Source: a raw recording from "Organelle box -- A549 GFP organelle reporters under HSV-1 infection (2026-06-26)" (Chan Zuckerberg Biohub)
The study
Live A549 human lung adenocarcinoma cells, each well carrying one GFP-tagged organelle marker, are left uninfected or given mCherry-tagged herpes simplex virus 1 (HSV-1) at MOI 3 and imaged on a spinning-disk confocal.

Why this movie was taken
It is one field of many in a collection pairing organelle reporters with infection; it was not chosen for what it shows and may be uneventful. This is infected well B2, with GFP-tagged H2BC21 marking chromatin. Other fields with this marker come from wells B2 and C2 (infected) and A2 (uninfected). Four panels of the same field: top left, GFP-H2BC21, a maximum projection that may not span the cells' whole depth; top right, label-free phase, one plane; bottom left, viral mCherry, which fills infected cells, one plane; bottom right, Hoechst (DNA), one plane. Seven frames, at 0, 3, 6, 9, 12, 15 and 18 h after virus was added; 0.352 µm per pixel. Cells can move, divide or detach unseen between frames. Fluorescence is reduced in size and shown at gamma 0.7 with fixed contrast; the brightest parts can saturate. Bleaching, drift and focus are uncorrected.

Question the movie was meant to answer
Do the chromatin marker, DNA stain, cell shape and viral mCherry signal change over 18 h after virus is added, and if so when and in which cells?

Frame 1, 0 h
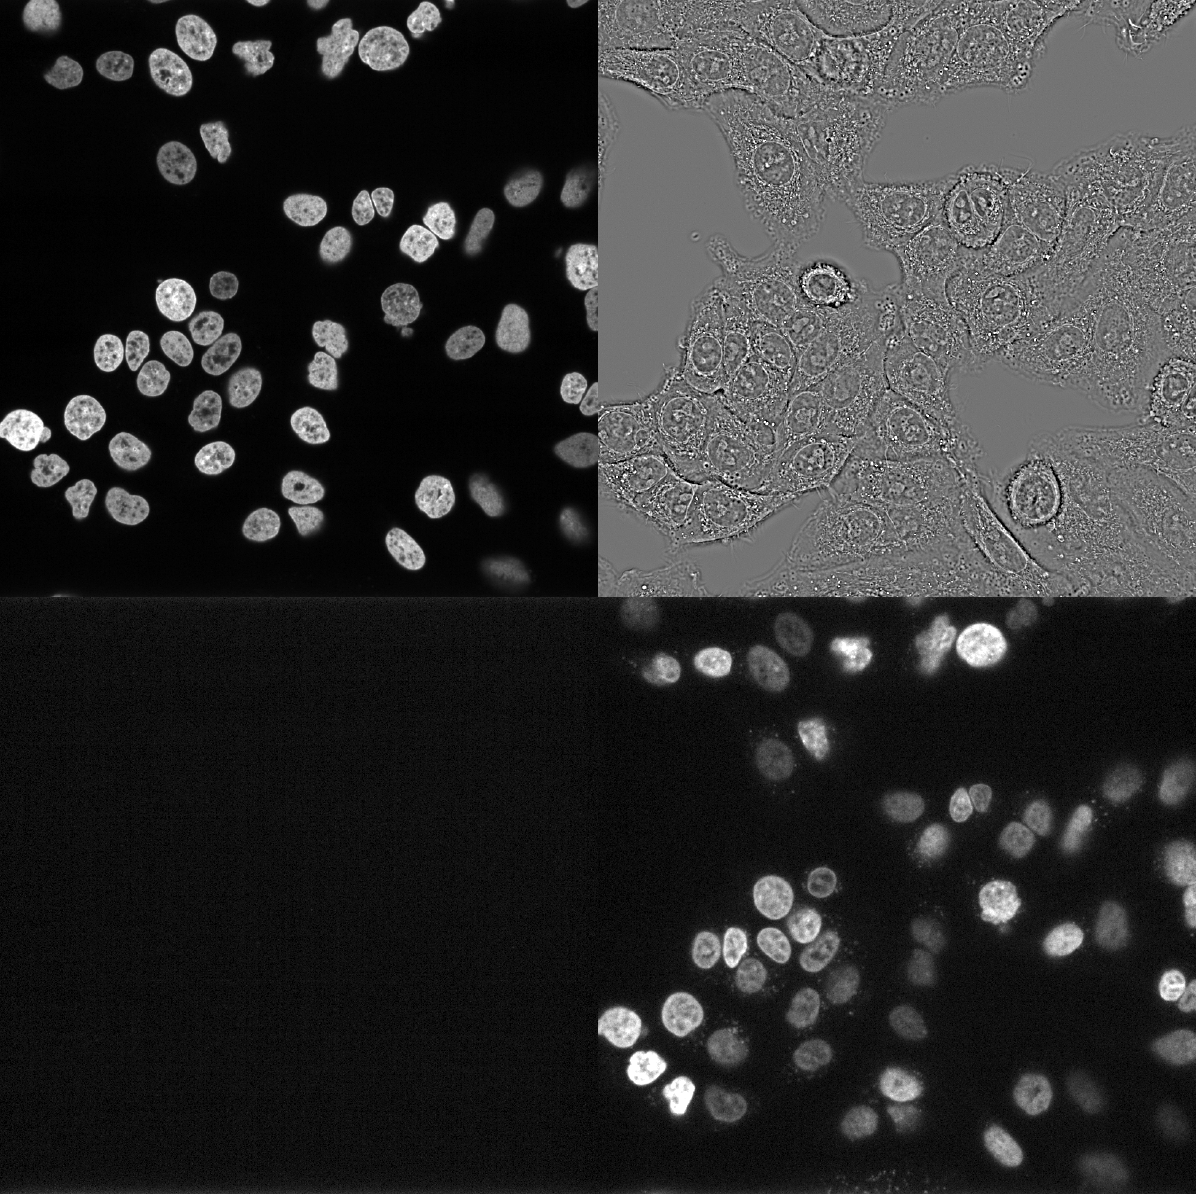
These A549 cells are lung adenocarcinoma epithelium growing as flat, adherent islands with open substrate between them. GFP-H2BC21 is histone H2B built into nucleosomes, so it maps host chromatin; Hoechst binds DNA directly. HSV-1 is known to deliver its genome through nuclear pores, transcribe it with host RNA polymerase II, then build replication compartments that push host chromatin toward the nuclear rim. The experiment asks when viral gene expression, reported by mCherry, begins in each cell, and whether chromatin and cell shape change with it. At MOI 3, random (Poisson) delivery would leave about 5% of cells without infectious virus, so differences in timing are expected.

At 0 h the population looks like an uninfected one. No cell shows mCherry above background, as expected before viral protein is made; this cannot tell us which cells have bound virus. Most nuclei are oval, with textured chromatin throughout and dark holes that are probably nucleoli, visible as dense bodies in phase. Most cells are spread, but a few are rounded, including one holding two small, closely apposed nuclei, perhaps recently divided or binucleate. Some nuclei are lobed, and one has a small chromatin body beside it, so irregular nuclei predate infection. Hoechst varies between cells, probably through dye uptake, DNA content and focal position.

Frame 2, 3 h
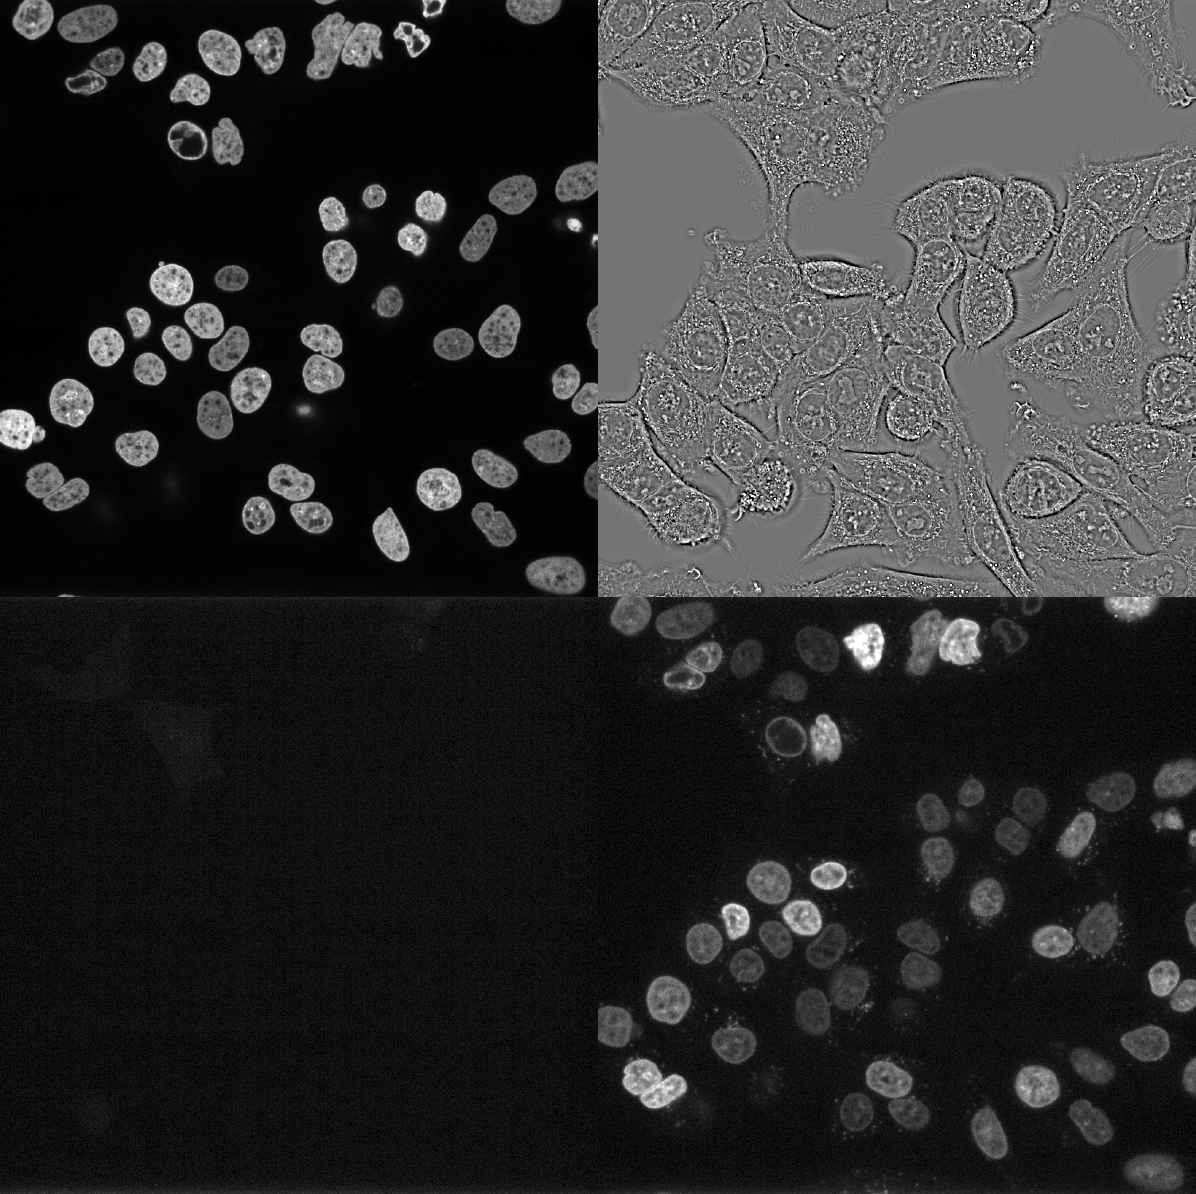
Viral gene expression has begun in a few cells, and it coincides with a striking reorganisation of host chromatin. Faint mCherry now fills a polygonal spread cell at the upper left, a neighbour nearer the top edge, one rounding cell at the margin of the lower-left island and, most weakly, a cell at the top. At each of the three upper sites, at least one nucleus has become hollow: GFP-H2BC21 is drawn into a rim with a few inward strands around dark space. Hoechst also outlines the rim, so DNA as well as tagged histone is depleted inside. This pattern fits chromatin displacement by expanding viral replication compartments, which in other cells displace tagged H2B as they coalesce [PMC6832731], although no viral replication marker is present to prove it.

Most nuclei remain textured and mCherry-negative, so onset is uneven; HSV-1 reporters elsewhere also start more than 3 h apart between cells infected together [PMC5671993]. Rounding has begun toward the lower left and centre, where the lifted cells' chromatin falls out of focus; mitosis, detachment or an early response to virus could explain that. Compact, blurred chromatin at the right edge lies where phase shows an intact cell, so a nucleus only partly captured in depth is as likely as a dying one.

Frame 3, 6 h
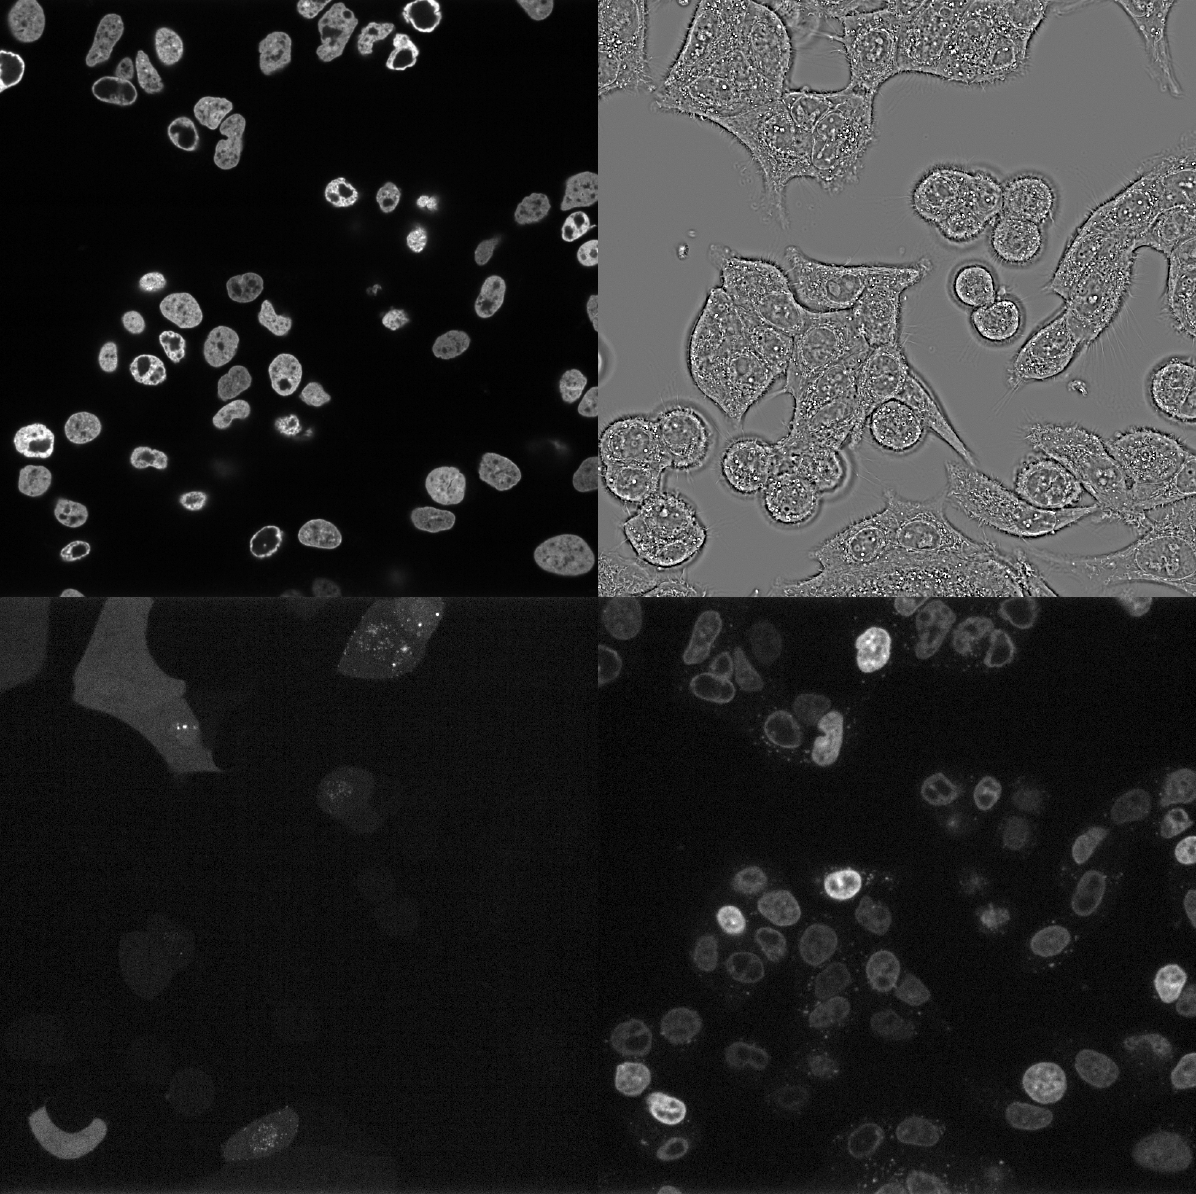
Infection is now spreading through the population in step with chromatin displacement: viral mCherry is detectable around roughly a third of nuclei, having risen in the upper-left and top cells, and a spread cell at the lower centre and one wrapped around a dim neighbour at the lower left now carry it clearly. Brighter cells commonly hold nuclei reduced to H2BC21 rims, though textured nuclei lie beside a rim in the upper-left cell. Several fainter cells show an apparent intermediate: one to three large voids separated by remaining chromatin, as expected if replication compartments expand and coalesce, though enlarged nucleoli could contribute. Other nuclei remain textured.

Many cells in the central and left islands have rounded into clusters, shrinking the cell-covered area from about 77% to 65% of the field. Uninfected fields spread over the same interval, so retraction goes with infection, probably through cytoskeletal and adhesion changes known in HSV-1 infection. Rounding does not track mCherry closely: several rounded cells are faint, and the brightest cell belongs to the rounded lower-left cluster, yet the next brightest are spread. The rounded central cell remains rounded with very faint mCherry, making ordinary mitosis less likely. The first mCherry puncta are most often found over or inside hollow nuclei, and the three largest all lie within nuclear outlines, so these are probably intranuclear foci of viral product or aggregate; smaller ones elsewhere could be cytoplasmic.

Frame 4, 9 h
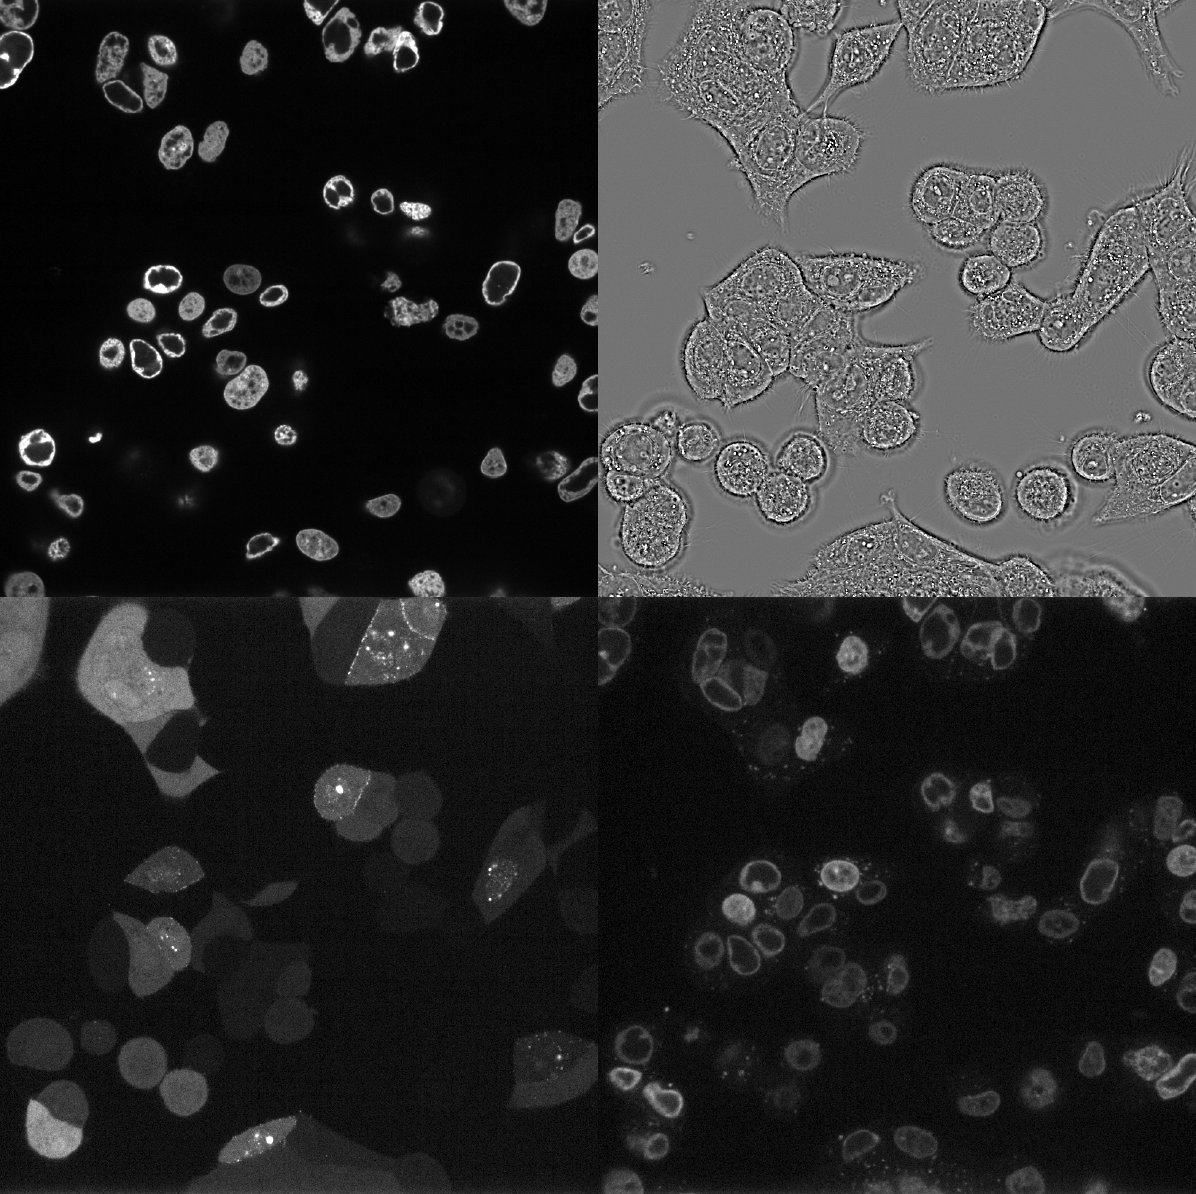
Most of the population has now entered viral gene expression, with mCherry detectable around about three quarters of nuclei, while host chromatin displacement lags behind it. mCherry has appeared through the central island, the rounded left cluster and the right side, at very different levels, and has risen in the early cells. In the central island, several nuclei that were textured or partly voided at 6 h are now H2BC21 rims, but others are only voided or still textured; about a third of the field's nuclei are clearly hollow. The partly voided ones that became rims favour expanding, merging replication compartments over enlarged nucleoli. A right-hand nucleus is newly hollow in a newly mCherry-positive cell.

In the upper-left cell, mCherry is slightly stronger over the hollow nucleus, so the reporter enters the space chromatin vacated. Most of the larger round mCherry bodies, about 2–3 µm across, also lie within nuclear outlines. Finer puncta, in contrast, line some contacts between infected cells. HSV-1 is known to direct virions to junctions for cell-to-cell spread [PMC8704881], so these may be viral cargo, but a vesicle or aggregate origin remains possible.

More cells have rounded at the lower right, while the bright upper cells stay spread. A compact piece of chromatin near the left cluster sits within an intact, mCherry-positive rounded cell, so a lifted nucleus only partly captured fits as well as death.

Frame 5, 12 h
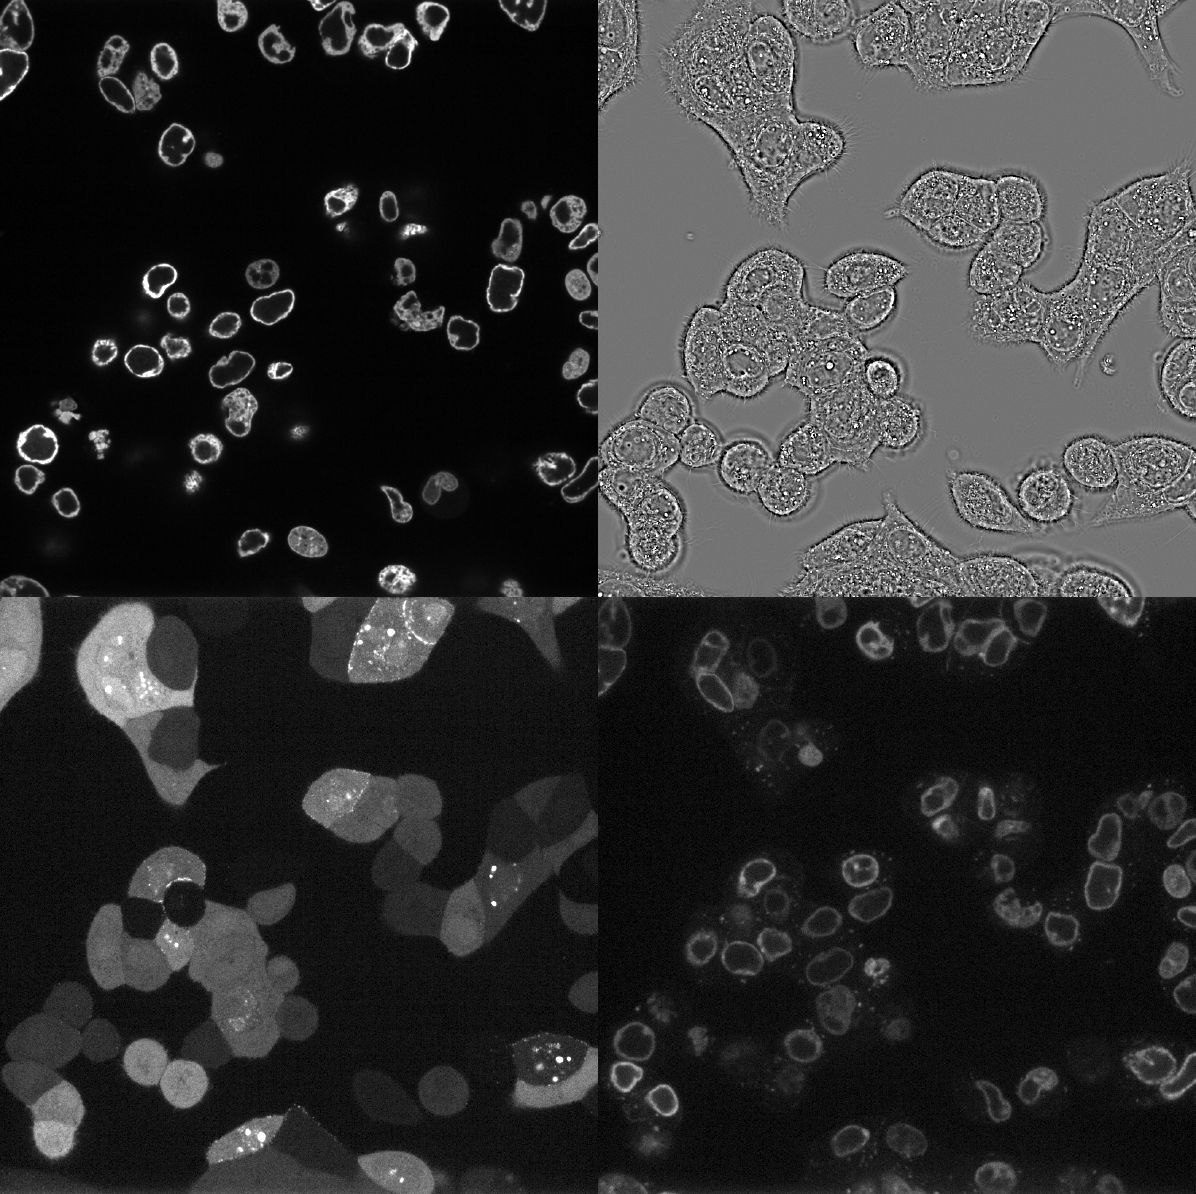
Chromatin displacement now catches up with viral expression: over half of the nuclei are hollow, nearly twice the share at 9 h, and mCherry rises across the lower central island, where most nuclei are thin H2BC21 rims. In a right-hand cell, chromatin with several voids at 9 h is now a rim around one cavity holding slightly stronger mCherry, further support for replication compartments merging. Chromatin can apparently reorganise before the reporter is clear. A spindle-shaped cell near the top seems to have joined the neighbouring island; its nucleus, solid at 9 h, is now voided in both H2BC21 and Hoechst with no mCherry above background.

Round bodies have enlarged inside nuclei. In the upper-left cell they sit in the chromatin-poor holes of a honeycombed nucleus, which points to viral product held in separate intranuclear compartments rather than to cytoplasmic vesicles. Finer puncta line a contact with a nearly mCherry-negative cell in the central island. Virion delivery there is possible, but that cell's nucleus, textured at 9 h, is already a rim, so it was probably infected before these puncta appeared.

Rounding is not always terminal: a round lower-right cell has apparently elongated, and central clusters have closed up, though the total covered area does not recover. Broken-looking chromatin near the left cluster lies in intact, mCherry-positive rounded cells, so clipped, lifted nuclei are at least as likely as death.

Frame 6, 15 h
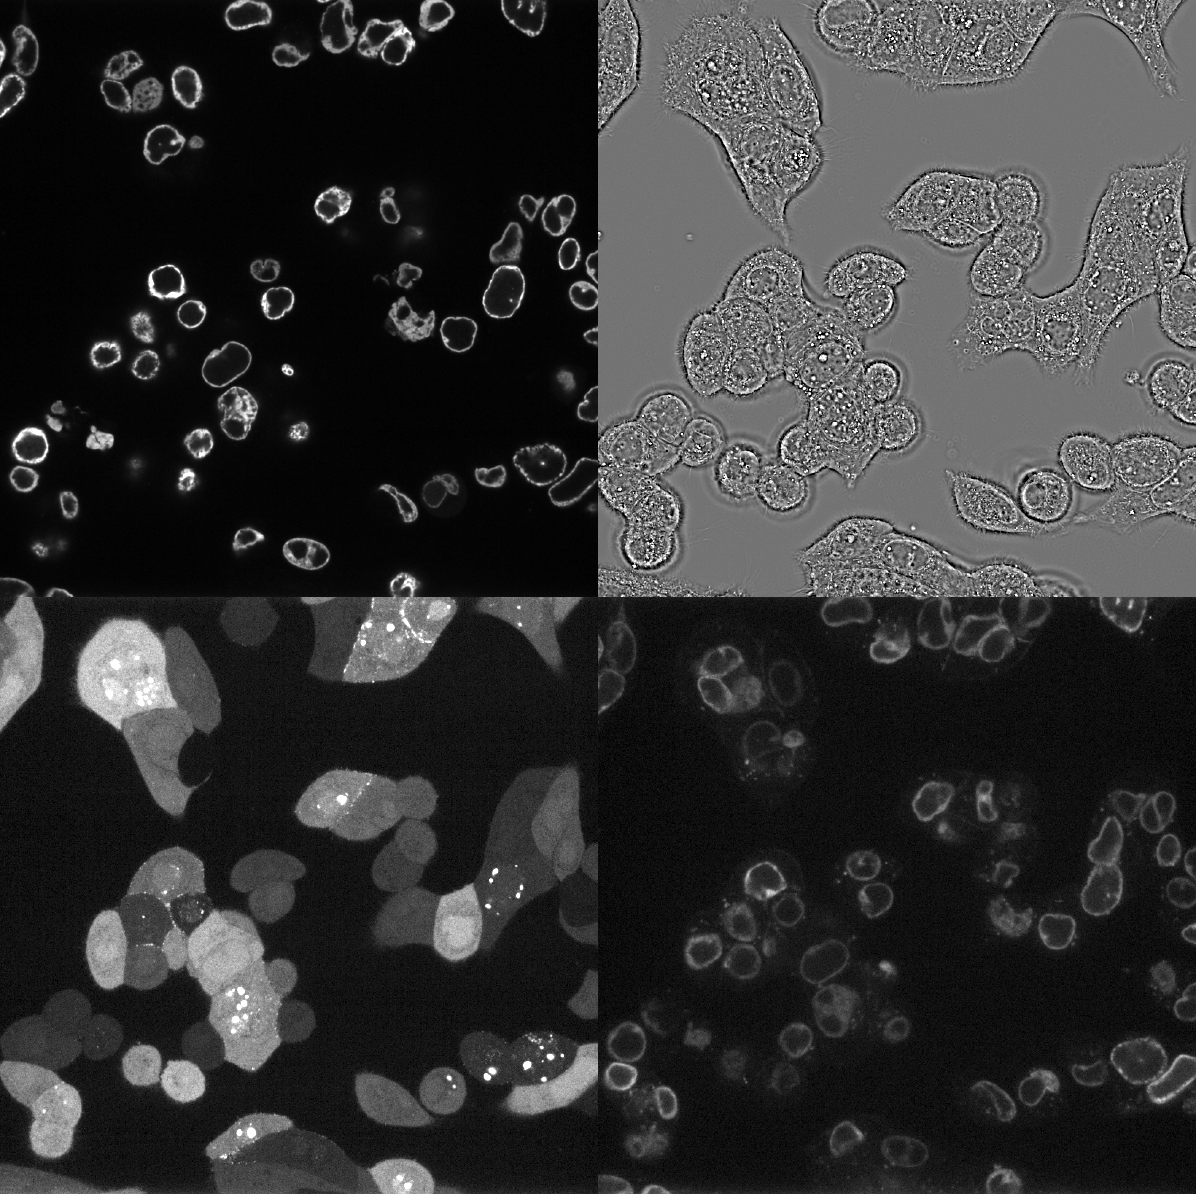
Viral expression is now reaching cells that lagged, while early-infected cells accumulate more product. In the central island, the nearly mCherry-negative cell touching the punctate contact has turned clearly positive with internal puncta, and a darker neighbour has brightened by a similar amount. Virus passing across the contact remains possible, but the punctate cell's chromatin was already a rim at 12 h, so slow reporter expression from an earlier infection fits better.

mCherry rises sharply in lower central-island cells and in one right-hand cell. Several hollow nuclei there now outshine their cytoplasm, so the reporter accumulates in the space chromatin vacated. In one lower central-island cell, small puncta have become round bodies about 2–3 µm across. They lie within the outline of its honeycombed nucleus, so they are probably growing intranuclear compartments or protein aggregates rather than cytoplasmic vesicles, although a body above or below the nucleus cannot be excluded. The upper-left cell shows the same more firmly: its bodies fill the holes between chromatin strands.

Chromatin displacement continues in late nuclei: a textured lower-centre nucleus now has separate voids, and one at the right edge is hollow. A cell with a small, compact nucleus beside the upper-left pair remains mCherry-negative. Most cells stay attached and retain mCherry, arguing against widespread lysis, although many remain rounded.

